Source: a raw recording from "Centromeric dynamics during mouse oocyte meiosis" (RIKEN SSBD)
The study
A collection of confocal time-lapses of mouse oocytes in meiosis, concerned with SUMO, PIAS ligases, Sgo2 and PP2A at centromeres, and with centromeric cohesion. Other recordings show oocytes lacking Sgo2, or expressing CENP-C fused to a dominant-negative form of the SUMO ligase PIAS1.

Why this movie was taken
It shows an Sgo2+/+ oocyte expressing mNeonGreen-CENP-C without the PIAS1 fusion, so it probably serves as a control. It is one of two recordings in this session, probably consecutive parts. Left panel: fluorescence, a maximum projection of 21 planes 1.2 µm apart, so depth is lost and objects at different heights can overlap. Green is mNeonGreen-CENP-C, which targets kinetochores; magenta is H2B-mCherry (chromosomes). Right panel: transmitted light, middle plane only. The field is 30 µm wide, at 0.068 µm per pixel. There are only 3 frames, about 1.8 min apart, from 0 to 3.596 min; the meiotic stage at the first frame is not recorded. Jumps of the whole field are probably the microscope re-centring. Images are smoothed, gamma 0.8, with fixed contrast per channel; bleaching is uncorrected. The movie was not chosen for what it shows and may be uneventful.

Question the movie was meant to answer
How are the chromosomes and kinetochores arranged in this Sgo2+/+ oocyte, and does anything change over these few minutes?

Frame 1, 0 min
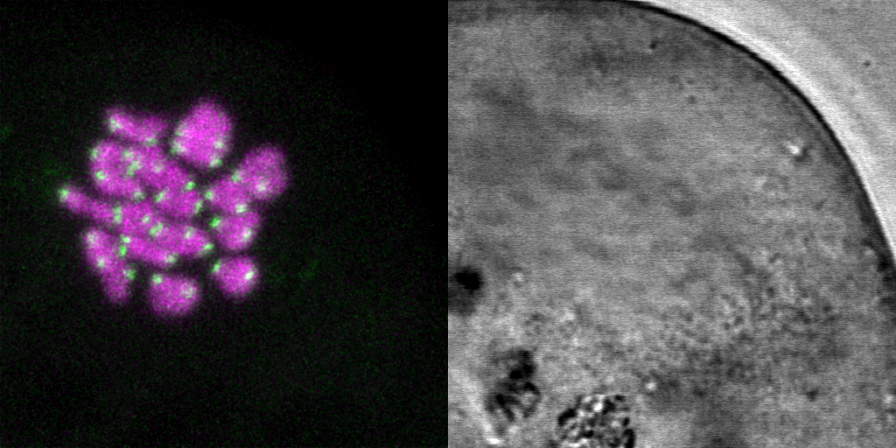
A mouse oocyte in meiosis I sorts 20 bivalents, each a pair of homologous chromosomes joined by crossovers and by cohesin along the arms. CENP-C builds the kinetochores that bind spindle microtubules, and in meiosis I the two sister kinetochores of each homolog normally act as one unit. In other work, separase cuts arm cohesin at anaphase I, while Sgo2 recruits PP2A to keep centromeric Rec8 cohesin uncut, so sisters stay together until meiosis II (PMC5612927). This oocyte has Sgo2 and no PIAS1 fusion, so it probably shows the normal arrangement; three frames test only whether that is stable over minutes.

The oocyte has broken down its nuclear envelope: its chromosomes are condensed bodies, with no nucleus or nucleolus in the transmitted-light plane. They form one cluster about 15 µm across, with its nearest edge 5 to 6 µm from the cortex, and no separated sets, so anaphase is not under way. Most of the roughly 38 distinct CENP-C foci fall into pairs 2 to 3 µm apart, nearly 4 µm in one outlying body, and the pairs share one oblique axis. That is close to the 40 units expected from 20 bioriented bivalents. Meiosis II dyads could give a similar number, but such wide pairs on bulky bodies favour prometaphase or metaphase I. Several peripheral bodies hold their foci on the side facing the cluster's interior, with arms outward. The cluster is as long along the shared axis as across it, which fits a plate on a strongly tilted spindle, partly end-on, or bivalents not yet fully aligned.

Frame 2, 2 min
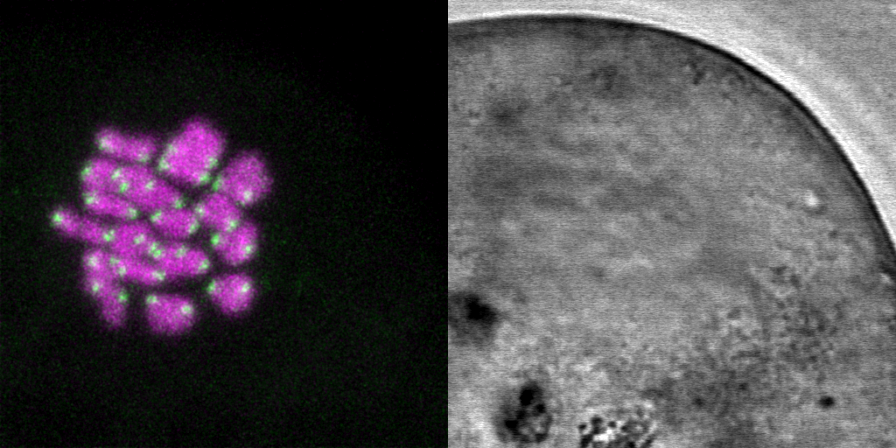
The oocyte keeps its bivalents joined, probably under balanced tension, rather than separating them: most can be matched body by body, and paired CENP-C foci remain about 2 to 3 µm apart, still 3.6 µm in the outlying body. The pairs keep one oblique axis across the cluster, as expected if the kinetochores of each bivalent are pulled toward opposite spindle poles.

The spindle itself probably shifts inside the oocyte. The bivalents move together about 1.5 µm relative to the cortex and to dark granule clumps deeper in the cytoplasm, which move with each other instead. Their distance to the nearest cortex hardly changes, so this is not an approach to the surface. They also turn by only about 3 degrees. Actin or cytoplasmic flow could push the spindle; neither is labelled.

Bivalents still make small adjustments. An outer one beside the largest body shifts about 1 µm relative to the cluster, carrying both foci; the collective turn explains part of this, leaving about 0.6 µm of its own movement. Two overlapping bodies on the opposite side become distinct. The largest body shows two foci at each end, 1 µm or more apart. Since mouse sister kinetochores are held tightly together in meiosis I (PMC4823989), and this body covers about twice the area of an isolated bivalent, it is probably two bivalents overlapping in depth. The arrangement fits prometaphase I or a tilted metaphase plate.

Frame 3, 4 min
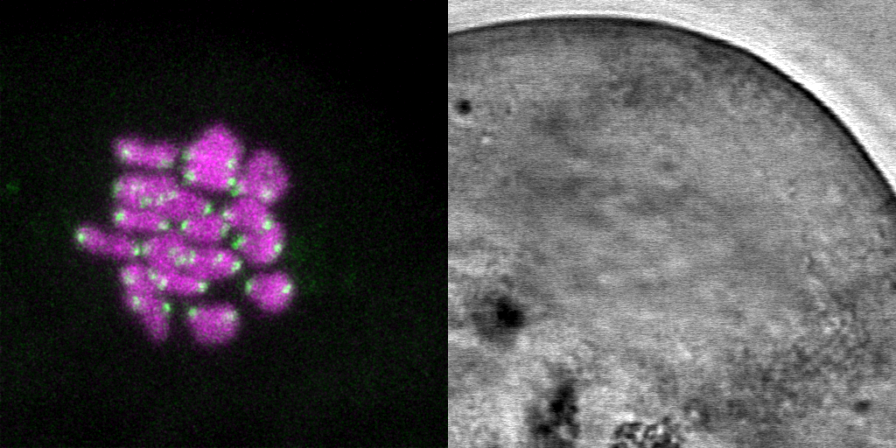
The spindle probably turns as a unit while its bivalents stay joined. Bivalents at opposite edges of the cluster are displaced in opposite directions around its centre, and most homologous CENP-C pairs swing the same way, with the whole cluster turning about 7 degrees, faster than in the previous interval and in the same sense. Cytoplasmic granules in the transmitted-light plane move about 2 µm together without an obvious turn, so the rotation probably belongs to the spindle rather than the whole oocyte, although that plane samples only one depth. This time the cortex, granules and bivalents are displaced nearly together, so the spindle drifts little more than half a micrometre within the cell. Cytoplasmic flow, actin or spindle-pole forces could drive the turn; none is labelled.

Pair spacing hardly changes overall: about 2 to 3 µm in most bivalents and 3.8 µm in the outlying one, much as before. Several pairs on the side facing the cortex lengthen by 0.3 to 0.6 µm, which may reflect a local change in tilt or stretch. Some foci in overlapping bivalents rearrange, by local movement or changing tilt. No homolog sets separate, so arm cohesion still holds, as expected before anaphase I. Without anaphase, Sgo2's protection of centromeres is not tested here.

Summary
The oocyte holds joined homologous chromosomes, probably under opposing pull, until it is ready to separate them. CENP-C anchors the kinetochores that grip microtubules, while crossovers and arm cohesin let each bivalent resist. Sgo2 is known from other work to protect centromeric cohesin so that sisters stay together beyond anaphase I (PMC5612927).

At 0 min the condensed chromosomes form one cluster about 15 µm across, with no nucleus visible. About 38 CENP-C foci are distinct, mostly in pairs that already share one axis, as expected on a bipolar spindle. The cluster is as long along that axis as across it, so the spindle is probably strongly tilted, or the bivalents are not yet fully aligned. By 2 min the cluster has shifted about 1.5 µm relative to the cortex and granules without approaching the cortex, and turned about 3 degrees; one outer bivalent also moves on its own. By 4 min it has turned about 7 degrees more, with little change in pair spacing, so the spindle probably moved and turned as a unit. Homologs do not separate.

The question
The movie answers partly. The chromosomes form one cluster of mostly separate bodies, and most CENP-C foci pair across a body, usually 2 to 3 µm apart and nearly 4 µm in the outlying one throughout. This favours bioriented bivalents in late prometaphase or metaphase I. Across all three frames the arrangement is essentially stable; only a small collective shift and turn and local adjustments occur. Projection prevents an exact count, foreshortens the pairs, obscures alignment along the spindle and leaves the stage inferred. Joined homologs do not by themselves show Sgo2 at work: an Sgo2-deficient oocyte in this dataset also holds its bivalents together before anaphase. Loss of protection shows at or after anaphase, although oocytes without Sgo2 are also reported to stretch their bivalents more at metaphase I (PMC3816256), so pair spacing in 3D could be compared earlier.

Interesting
1. Most CENP-C pairs turn together, slowly from 0 to 2 min and faster from 2 to 4 min, and the cluster shifts within the oocyte in the first interval. Forces from actin, cytoplasmic flow or spindle poles may move the spindle. I am fairly confident of the turn and shift, but not of their cause; a tilt change could contribute to the turn. Two other Sgo2+/+ oocytes in the dataset usually turn about 2 degrees between frames, sometimes 5 or more, so this is probably ordinary spindle motion. Labelling microtubules and actin, tracking foci in 3D and perturbing actin would test this.

2. The largest body keeps two foci at each end, about 1 µm or more apart. Two bivalents overlapping in depth are the likeliest reading: the body covers about twice the area of an isolated bivalent, and mouse sister kinetochores normally stay tightly together in meiosis I (PMC4823989). One bivalent with split sisters is not excluded. The original planes could distinguish them.

3. Several peripheral bivalents hold CENP-C toward the cluster's interior with chromosome mass outward, in all three frames. Arms may be excluded from the spindle. This resembles the prometaphase belt described in mouse oocytes (PMC3816256), but bivalents also fill the middle, as they would once chromosomes have entered the spindle or formed a plate. Confidence is low to moderate; 3D imaging with labelled tubulin would test it.

